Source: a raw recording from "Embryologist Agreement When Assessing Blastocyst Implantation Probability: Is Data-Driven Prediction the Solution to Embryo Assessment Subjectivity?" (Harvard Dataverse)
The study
The videos were graded by embryologists and by a model for implantation probability, and three embryologists gave Gardner scores. Grades and outcomes for this embryo are not given. There are no treatment or control groups.

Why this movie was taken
It is one of a collection made to compare embryo assessments, not chosen for a particular event, and may be uneventful. One living human IVF embryo lies in a round microwell of a time-lapse incubator (EmbryoScope-type, inferred). Grey is label-free transmitted light at one focal plane; the large ring is the well wall. No markers, stimulus or treatment are recorded; insemination method and culture conditions are unknown. 565 frames, about 15 min apart (slightly uneven), run from 0.3 h to 141.6 h on the instrument's clock; frame 100 = 25.0 h, 200 = 50.1 h, 300 = 75.1 h, 400 = 100.1 h, 500 = 125.3 h. Clock zero is inferred to be insemination. Pixel size is unknown. Made from compressed MP4, shrunk to 360 px, bottom-corner labels blanked, one fixed contrast, no registration. Abrupt whole-field shifts in position, focus or brightness are probably from the instrument or dish handling.

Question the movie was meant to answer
What does this embryo do over the recording, when do visible changes occur, and what could an observer use to assess it?

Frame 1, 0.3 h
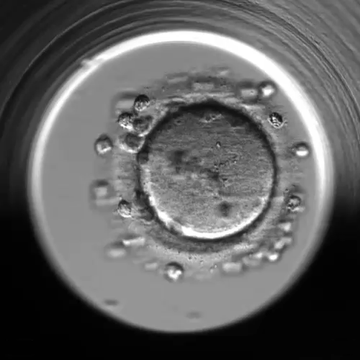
A single human egg, probably just inseminated, fills its zona pellucida as one round cell, with no cleavage furrow and no pronuclei that I can make out. That fits 0.3 h: in other human embryos, sperm entry triggers calcium oscillations that release the egg from metaphase II arrest, the second polar body follows within a few hours, and pronuclei form later. Fertilisation itself cannot be confirmed here, and I cannot identify a polar body.

The cytoplasm looks finely granular, with a few darker patches that could be organelle clusters or out-of-focus cells lying over the egg. Around the zona, a halo of small rounded cells is probably leftover cumulus and corona cells, which fed the oocyte through gap junctions in the follicle. Their presence does not settle whether IVF or ICSI was used, because stripping is often incomplete.

Normally the zygote divides without growing, running on maternal RNA and protein until its own genome takes over around the 4- to 8-cell stage. Its cells then compact and form a blastocyst, with trophectoderm pumping fluid around an inner cell mass. The recording, lasting nearly six days, tests which steps this embryo completes and when, along with its symmetry, fragmentation and blastocyst quality.

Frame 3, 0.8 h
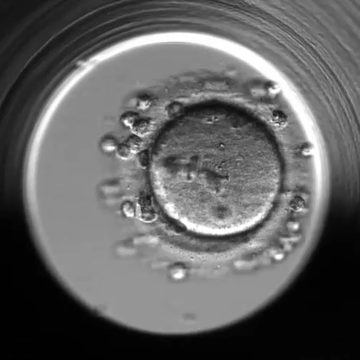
The egg is still one round cell half an hour on, with no furrow, no pronuclei and no polar body I can identify. That is expected: if a sperm has entered, finishing meiosis II and building pronuclei takes hours, and the early calcium oscillations and cortical granule release cannot be seen in unlabelled light.

What does change is position. The egg and its loose coat drift across the well, and the egg outline moves further than the cumulus cells along one flank, so several that overlapped its rim now sit clear of it. The egg is probably settling or rolling inside a soft remnant of hyaluronan matrix, passively rather than through any contraction of its own.

The dark patches lag behind the egg and stay nearly fixed relative to the well. That weakens my organelle-cluster reading and favours out-of-focus cumulus cells or debris beneath the egg, so they should not be scored as cytoplasmic defects yet.

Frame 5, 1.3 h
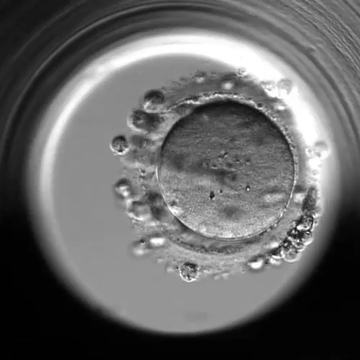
The egg remains one undivided cell, and its equator now shows much better, because the focal plane jumps between 1.1 and 1.3 h. The plasma membrane becomes a thin, smooth, nearly circular line, so the thick dark rim seen earlier was defocus, not a cortical change. Outside it, the zona shows as a pale band with a granular outer edge, where cumulus remnants still cling. The membrane lies close to the zona over much of its circumference, with no clear wide perivitelline space.

Small, sharp specks appear in the central cytoplasm; they are probably refractile inclusions such as lipid or lysosomal bodies brought into focus, and none resembles a pronucleus. The larger dark patches blur instead, supporting out-of-plane material. I still cannot identify a polar body, which may lie above or below this plane.

Different cumulus cells sharpen or fade together, so this is not cell loss or regrouping. The continued sideways shift is probably passive or optical.

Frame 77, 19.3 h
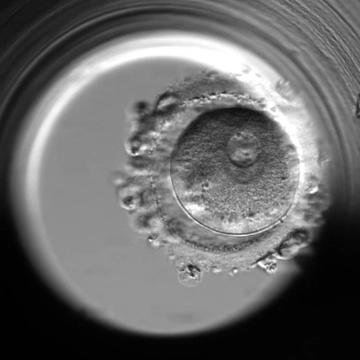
The egg has been activated and is now a zygote, still one cell at 19.3 h. A pale rounded patch, the first sign of a pronucleus, appears by about 5.3–5.8 h; by 6.6–7.3 h it has a faint outline and small bodies, probably nucleolar precursors, and by 10.3 h its envelope is a sharp circle that then grows and shifts slightly toward the centre. A second group of small bodies lies just beside it from about 7 h, and from about 10 h a fainter arc overlaps its inner side, probably the second pronucleus below focus. Two would indicate normal fertilisation, but one plane cannot settle the count, and a single pronucleus could mean parthenogenetic activation. I still cannot identify a polar body.

In other human zygotes, a sperm-derived microtubule aster draws the pronuclei together while DNA replicates, fitting this close, overlapping pair.

The egg also becomes slightly smaller, mostly by 4.3 h, and the perivitelline space widens. This may be cortical contraction after activation, with focus perhaps contributing. The cytoplasm later looks paler along part of the cortex, possibly because organelles have withdrawn inward.

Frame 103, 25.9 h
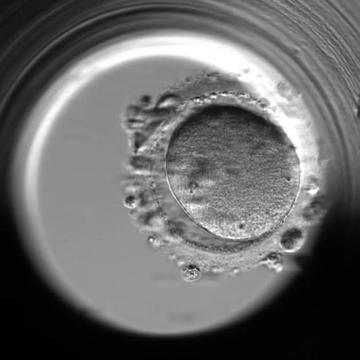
The zygote has entered its first mitosis. The pronuclear envelope is still sharp at 22.6 h and gone by 23.6 h, and no pronucleus returns, so this is probably envelope breakdown rather than defocus, since the plasma membrane stays crisp. The fainter second arc disappears over the same interval, which fits two pronuclei breaking down together but still does not prove the count. In other human zygotes, CDK1–cyclin B dismantles the lamina and frees the chromosomes for spindle assembly; neither can be resolved here.

The cytoplasm then becomes more uniform, and granular material reaches the formerly pale cortex, probably because organelles disperse as the interphase microtubule array is remodelled. By 25.9 h the cell has lost its round outline: one flank flattens and the cell lengthens obliquely, narrowing the perivitelline space at one end. This is probably anaphase elongation or early cortical contraction before cytokinesis, but no furrow is visible.

A neighbouring cumulus cell also rounds up, perhaps losing adhesion.

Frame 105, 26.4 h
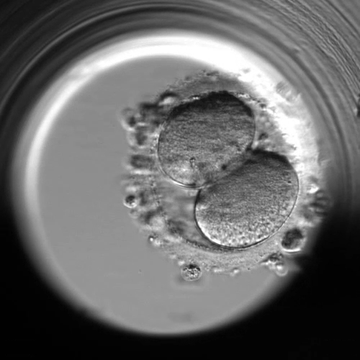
The zygote has cleaved into two blastomeres in about half an hour. By 26.1 h furrows indent both flanks, one of them exactly where the cell had flattened, so that flattening was probably early cortical contraction at the cell's equator. The cell lengthens at right angles to the furrows until its ends press against the zona. By 26.4 h a boundary separates two rounded cells of similar area in this plane. In other animal cells, the anaphase spindle activates RhoA at the equator, and an actin–myosin ring then draws the membrane inward. Daughter nuclei are not yet visible, and a thin bridge could still connect the cells.

Small bodies appear in the cleft on one side. They may be polar body material uncovered as the cells part, or small fragments shed at the furrow. I see no extensive fragmentation.

For assessment, the two-cell stage comes roughly 3 h after pronuclear breakdown, within the usual range for human embryos, with a direct, fairly even two-way split.

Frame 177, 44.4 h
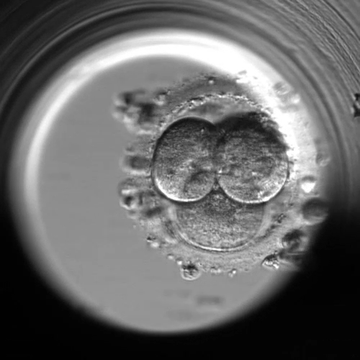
Each blastomere has completed an interphase and both have divided, almost certainly making a four-cell embryo. Small bodies multiply in the cleft within half an hour of the first cleavage, and by 27–28 h a fragment cluster, too large for polar bodies alone, fills one side of it; cytoplasm was therefore shed as, or just after, the first furrow closed.

Daughter nuclei appear by 29.4 h. The lower cell's nucleus looks lobed at first, is single by about 32 h and contains small, probably nucleolar bodies; it is last seen at 35.9 h and gone by 36.4 h, probably as its envelope breaks down. Both cells are undivided at 38.2 h, and by 38.4 h each contains two overlapping outlines, so they divide within the same 15 min, about two hours after nuclear loss. The two-cell stage lasts about 12 h, compatible with a normal second cycle in human embryos.

Over the next hour the cells slide past one another, and by 41.4 h they have repacked: two lie side by side in focus, with a third partly beneath them and a gap opened against the zona. This fits a tetrahedral arrangement favoured by cell adhesion, although the fourth cell is not separately resolved at 44.4 h. The fragments largely leave view during this repacking, probably hidden by it, though some resorption is possible.

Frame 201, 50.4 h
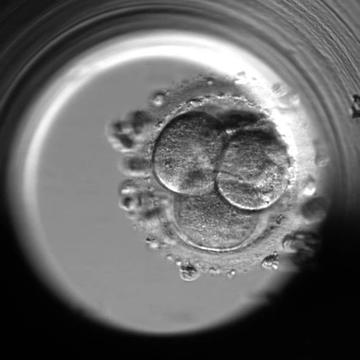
The embryo is between divisions, its blastomeres still in the third cycle and sliding past one another rather than cleaving. Between about 45 and 48 h the two focused cells lose their side-by-side alignment: one moves toward the zona while its neighbour slips toward the third cell and overlaps it. The third cell and zona stay put, so this is real repacking, not drift. Cortical tension and cell adhesion probably drive it, as the still-rounded cells show no compaction.

A curved line seen through the neighbouring cells probably marks the hidden edge of the third cell. As the sliding cell withdraws, its upper margin emerges, separating it from dark out-of-focus material beneath the zona. That could be the earlier fragment cluster or part of the fourth blastomere; only three cells can be counted with confidence here, although the paired divisions at 38.4 h make a fourth, hidden cell likely. I cannot make out clear nuclei or a new furrow. The pause is not yet a delay: human embryos commonly begin the third round of divisions at around 50 h or later.

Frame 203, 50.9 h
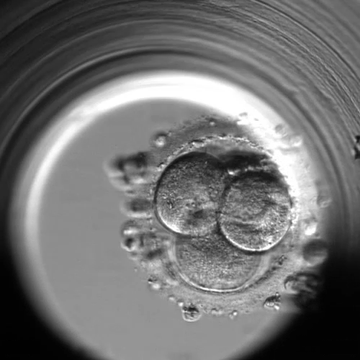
The embryo stays in interphase, or at least shows no sign of dividing. The three visible blastomeres keep their rounded outlines, sizes and contacts over this half hour, with no furrow, elongation or clear nucleus. The large displacement by 50.9 h carries the well, zona and blastomeres together, so it is dish or stage movement and not the embryo moving. The sliding I described up to about 48 h has therefore largely stopped, probably because adhesion and cortical tension have brought the cells to a stable packing inside the zona.

Fine vesicles beside the dark patch in one blastomere look crisper and the curved line across its neighbour fainter, as a slight focus change would produce, so neither shows organelle rearrangement. The dark material under the zona persists with a row of small bright specks along its edge. That is compatible with fragments but does not exclude a fourth blastomere, and the cell count stays unresolved.

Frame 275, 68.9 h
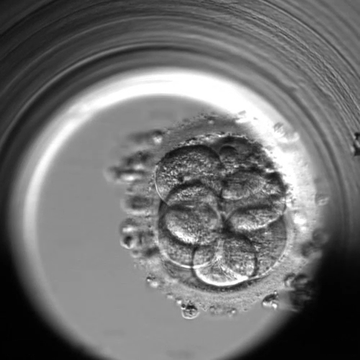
The embryo goes through an asynchronous third round of cleavage, reaching at least six and probably seven or eight cells. A nucleus is visible in the blastomere beside the fragments from about 52 h and fades by about 53.6 h. The blastomere on the opposite side divides first, giving two overlapping daughters at 54.7–55.0 h. The one beside the fragments then swells in outline and cleaves at 55.5–56 h: one daughter stays by the fragments, while the other rounds up over the third cell. The third cell divides only at 60.5–61 h, about six hours after the first, and its daughters lie on either side of the rounded cell.

These three divisions account for six cells. The fourth blastomere and its daughters are never cleanly resolved and are probably the deeper, out-of-focus cells. By 68.9 h two ovals lie where the cell beside the fragments was; they probably outline where it overlaps neighbours above and below it, though a late division cannot be excluded.

Small bodies under the zona become distinct again by about 65.9 h, so the earlier cluster was probably hidden, not largely resorbed. Borders remain separate, without clear compaction. In other human embryos the major wave of genome activation occurs around now; uneven division timing and fragmentation are useful assessment points.

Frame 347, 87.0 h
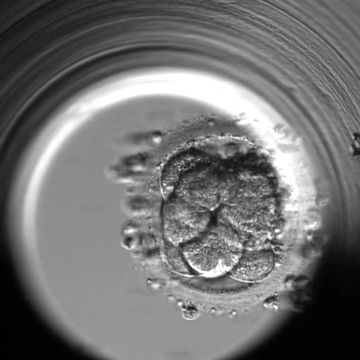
The embryo holds at roughly the eight-cell stage until about 75 h, compacts, and then abruptly loosens. The overlapping cells on each side stay distinct at first; their facing borders fade from 78 h on one side and by 84 h on the other as the cells flatten together. By 86.0 h compaction is nearly complete: the margin is almost smooth, the mass has drawn back from part of the zona, and only one flank cell keeps a clear, straight border. In other human embryos, actomyosin tension at the free surface pulls cells together while E-cadherin holds their contacts, preparing for polarity and the first lineage choice.

Between 86.3 and 87.0 h this partly reverses. One cell first stands out with a two-part outline, perhaps dividing or overlapping a neighbour; by 87.0 h the cells meet around a dark star-shaped cleft, probably an intercellular gap rather than a blastocoel, and two rounded cells bulge at one end. The smaller lies where the flank cell was, so it is probably that cell rounding up or its daughter. Mitotic rounding, which weakens contacts while surface tension rises, is the likeliest cause of the loosening. The fragments remain beside the mass, under the zona. Compaction onset at 78–84 h and this relapse are useful assessment points.

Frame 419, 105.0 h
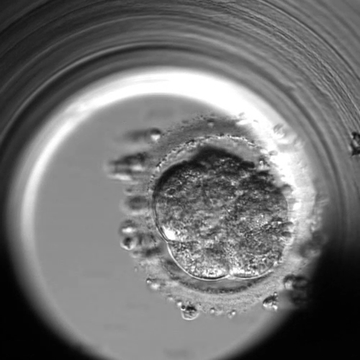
The embryo loosens further, then compacts a second time into a morula that stays mechanically restless without visibly cavitating. From 87.5 to about 90 h several cells round up and extra outlines appear, fitting a fourth round of cleavage, and one cell sits as a separate sphere on the mass. From about 90.5 h that sphere flattens against its neighbours step by step, and by about 92.3 h it has merged into the contour; this gradual spreading shows it being drawn in, probably by cortical tension and cadherin adhesion, rather than lost from focus. By 93.0 h most internal borders have faded and the mass pulls clear of the zona at both ends. The star-shaped cleft closes too, supporting an intercellular gap rather than early blastocoel.

Lobes then reappear by 96.0 h, smooth out by 99.0 h and return by 102.0 h, while the zona stays put. Dividing surface cells, fluctuating contractility or rolling of the mass could explain this. Dark material, probably including fragments, remains outside the mass under the zona.

At 105.0 h the margin is still scalloped and no fluid cavity is evident. In one clinical series euploid embryos completed the morula at about 84 h and a full blastocyst at about 107 h on average, with a wide spread (PMC12652751), so this embryo is on the late side but not arrested.

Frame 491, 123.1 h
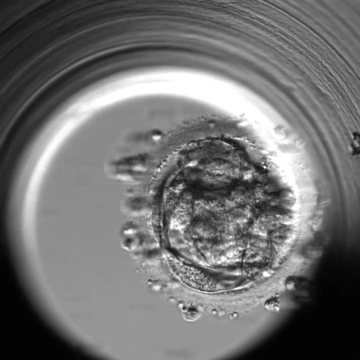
The embryo probably cavitates, turning from a morula into an early blastocyst. Until 111 h it is still a lobed, solid-looking mass. At 113–114 h it draws back from the zona on one flank while one cell bulges at the bottom, probably through contraction and rearrangement. From about 115 h a curved boundary appears inside and shifts from frame to frame, so it could be a small fluid space or a rounded inner group of cells. The clearest sign of fluid comes at 120.3–120.8 h, when a smooth-walled clear pocket opens beneath the zona within about half an hour; by 123 h it is largely hidden again, while other clear spaces lie behind a thin rim resembling stretched trophectoderm. In other mammalian embryos, Na⁺/K⁺-ATPase drives salt and water inward while tight junctions seal the epithelium, so fluid pressure opens the blastocoel.

By 123.1 h the embryo nearly fills the zona, which shows no clear thinning, so expansion is limited. The bulging cell, now coarsely granular, has flattened into a crescent against the zona; it may be an excluded blastomere or part of the trophectoderm. An inner cell mass cannot be identified with confidence among the overlapping cells. Visible cavitation from about 115–120 h is rather late but compatible with continued development; expansion and cell-lineage quality remain to be assessed.

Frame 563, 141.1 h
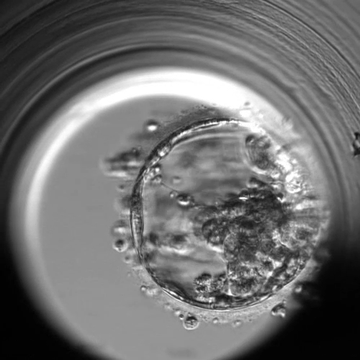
The embryo becomes an expanded blastocyst, after a setback. A clear cavity opens along one flank by 126.1 h and is widest at about 127 h; the granular crescent thins into its outer wall, favouring trophectoderm over an excluded cell. From about 128 h cells bulge into the cavity, and by 132.1 h it is nearly lost. The embryo's outline barely shrinks, far short of the 50% volume loss used elsewhere to define collapse (PMC6993169), so this is probably partial fluid loss or cell rearrangement; rolling could contribute.

Clear pockets are growing again by 133 h and merge into a broad blastocoel. Expansion of the whole embryo is under way by 137 h, pauses briefly near 137.6 h, then adds roughly a sixth to the diameter between 138.1 and 141.1 h, the fastest so far. This implies that trophectoderm junctions now hold pumped fluid under pressure. The embryo's edge moves outward further than most of the attached cumulus cells, so the zona is thinning, but I see no hatching.

A thin trophectoderm lines the cavity. The dark, lumpy mass on one side probably includes the inner cell mass, but loose granular cells or debris obscure its limits. Between about 139 and 141 h, as the cavity widens, the gap between a tip of this mass and the opposite wall is spanned by a lengthening, beaded thread, probably a cytoplasmic string drawn out from a former contact. Expansion is convincing; inner cell mass quality is not.

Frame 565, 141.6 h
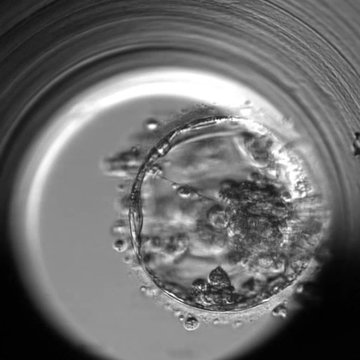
The blastocyst is still expanding, and its inner contents are separating as the cavity spreads. Its diameter grows by roughly 2% in half an hour, and the attached cumulus cells are pushed outward with it, most of them by less, so trophectoderm pumping probably continues to stretch the zona. I see no hatching.

The dark mass, probably including the inner cell mass, was joined to granular cells on the adjacent wall at 141.1 h. By 141.6 h its lower part has pulled away and a clear gap separates them. One wall-side cell is left with a tip pointing into the cavity, perhaps drawn out by a parting contact. Fluid pressure and contraction within the mass could both do this, though rolling could contribute. The lobed edge facing the cavity gives way to one rounded cell.

The beaded strand straightens and stays attached at both ends, supporting a cytoplasmic string under tension. The mass is now easier to delimit, but loose cells still prevent confident inner cell mass grading, and implantation cannot be inferred.

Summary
A human embryo first divides without growing, using maternal stores, then builds an epithelium that pumps fluid into a cavity. Here the egg formed at least one pronucleus (a faint patch by about 5.3–5.8 h, sharp by 10.3 h), probably two, which disappeared at 23.1–23.6 h as mitosis began. The zygote flattened along its future furrow at 25.9 h and had become two cells by 26.4 h, shedding fragments into the cleft soon after. Both cells divided together at 38.2–38.4 h, probably giving four. The third round was asynchronous: three blastomeres divided at about 54.7–55, 55.5–56 and 60.5–61 h, giving at least six and probably seven or eight cells by 68.9 h. Cell borders faded from 78–84 h and the embryo was nearly compact at 86.0 h, but it loosened within an hour as cells rounded up, probably for the fourth cleavage, and compacted again into a morula by about 92–93 h. Lobes returned and were still present at 105.0 h. Cavitation probably began around 115–120 h, with a first distinct clear pocket at 120.3–120.8 h. A larger cavity, widest near 127 h, was nearly lost at 132.1 h, was refilling by 133 h, and the blastocyst expanded quickly after 138.1 h. By 141.6 h a thin trophectoderm enclosed a broad blastocoel and the zona had thinned, without visible hatching.

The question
The movie answers partly. It clearly shows development from one cell to an expanded blastocyst, and it times pronuclear loss (23.1–23.6 h), first cleavage (25.9–26.4 h), second cleavage (38.2–38.4 h), compaction (from 78–84 h), its relapse (86.3–92 h) and final expansion (138.1–141.6 h). An observer could also score the direct, fairly even first division, fragments in the cleft (from 26.6 h), the six-hour spread of the third cleavage, rather late cavitation and the cavity's temporary loss. Pronuclear number, the fourth blastomere and its daughters, and the exact start of cavitation remain uncertain in one focal plane. At 141.6 h expansion is convincing, but granular cells obscure the inner cell mass. Without a grade or outcome, implantation cannot be inferred.

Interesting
The beaded strand from the dark mass to the opposite wall lengthened from about 139 h as the cavity widened, so it was probably drawn out of a former contact between inner cell mass and trophectoderm; it may also carry material. Such strings are common, seen in about four-fifths of transferred blastocysts in one series (PMC9366165). I am moderately confident it is cellular. Membrane and actin labelling with fast three-dimensional imaging, then laser cutting, would test continuity, transport and tension.

The embryo lost a nearly finished compaction within an hour at 86–87 h, then rebuilt it by about 92 h, taking back a cell that had rounded into a separate sphere. I am confident of the change, and moderately confident that mitotic rounding caused it. Chromatin and E-cadherin imaging, with a mitotic block, would test this.

The first large cavity was nearly lost between 128 and 132 h while the embryo barely shrank. Cells may have bulged into it as junctions leaked, or the embryo may have rolled. Confidence in the change is moderate, in its cause low. Volume imaging with a junction-tracer assay would separate these. The granular cell that bulged earlier thinned into this cavity's wall at 126–127 h, so it was probably trophectoderm; the dark granular cells on the wall at 141.6 h remain unexplained, and viability stains would help.

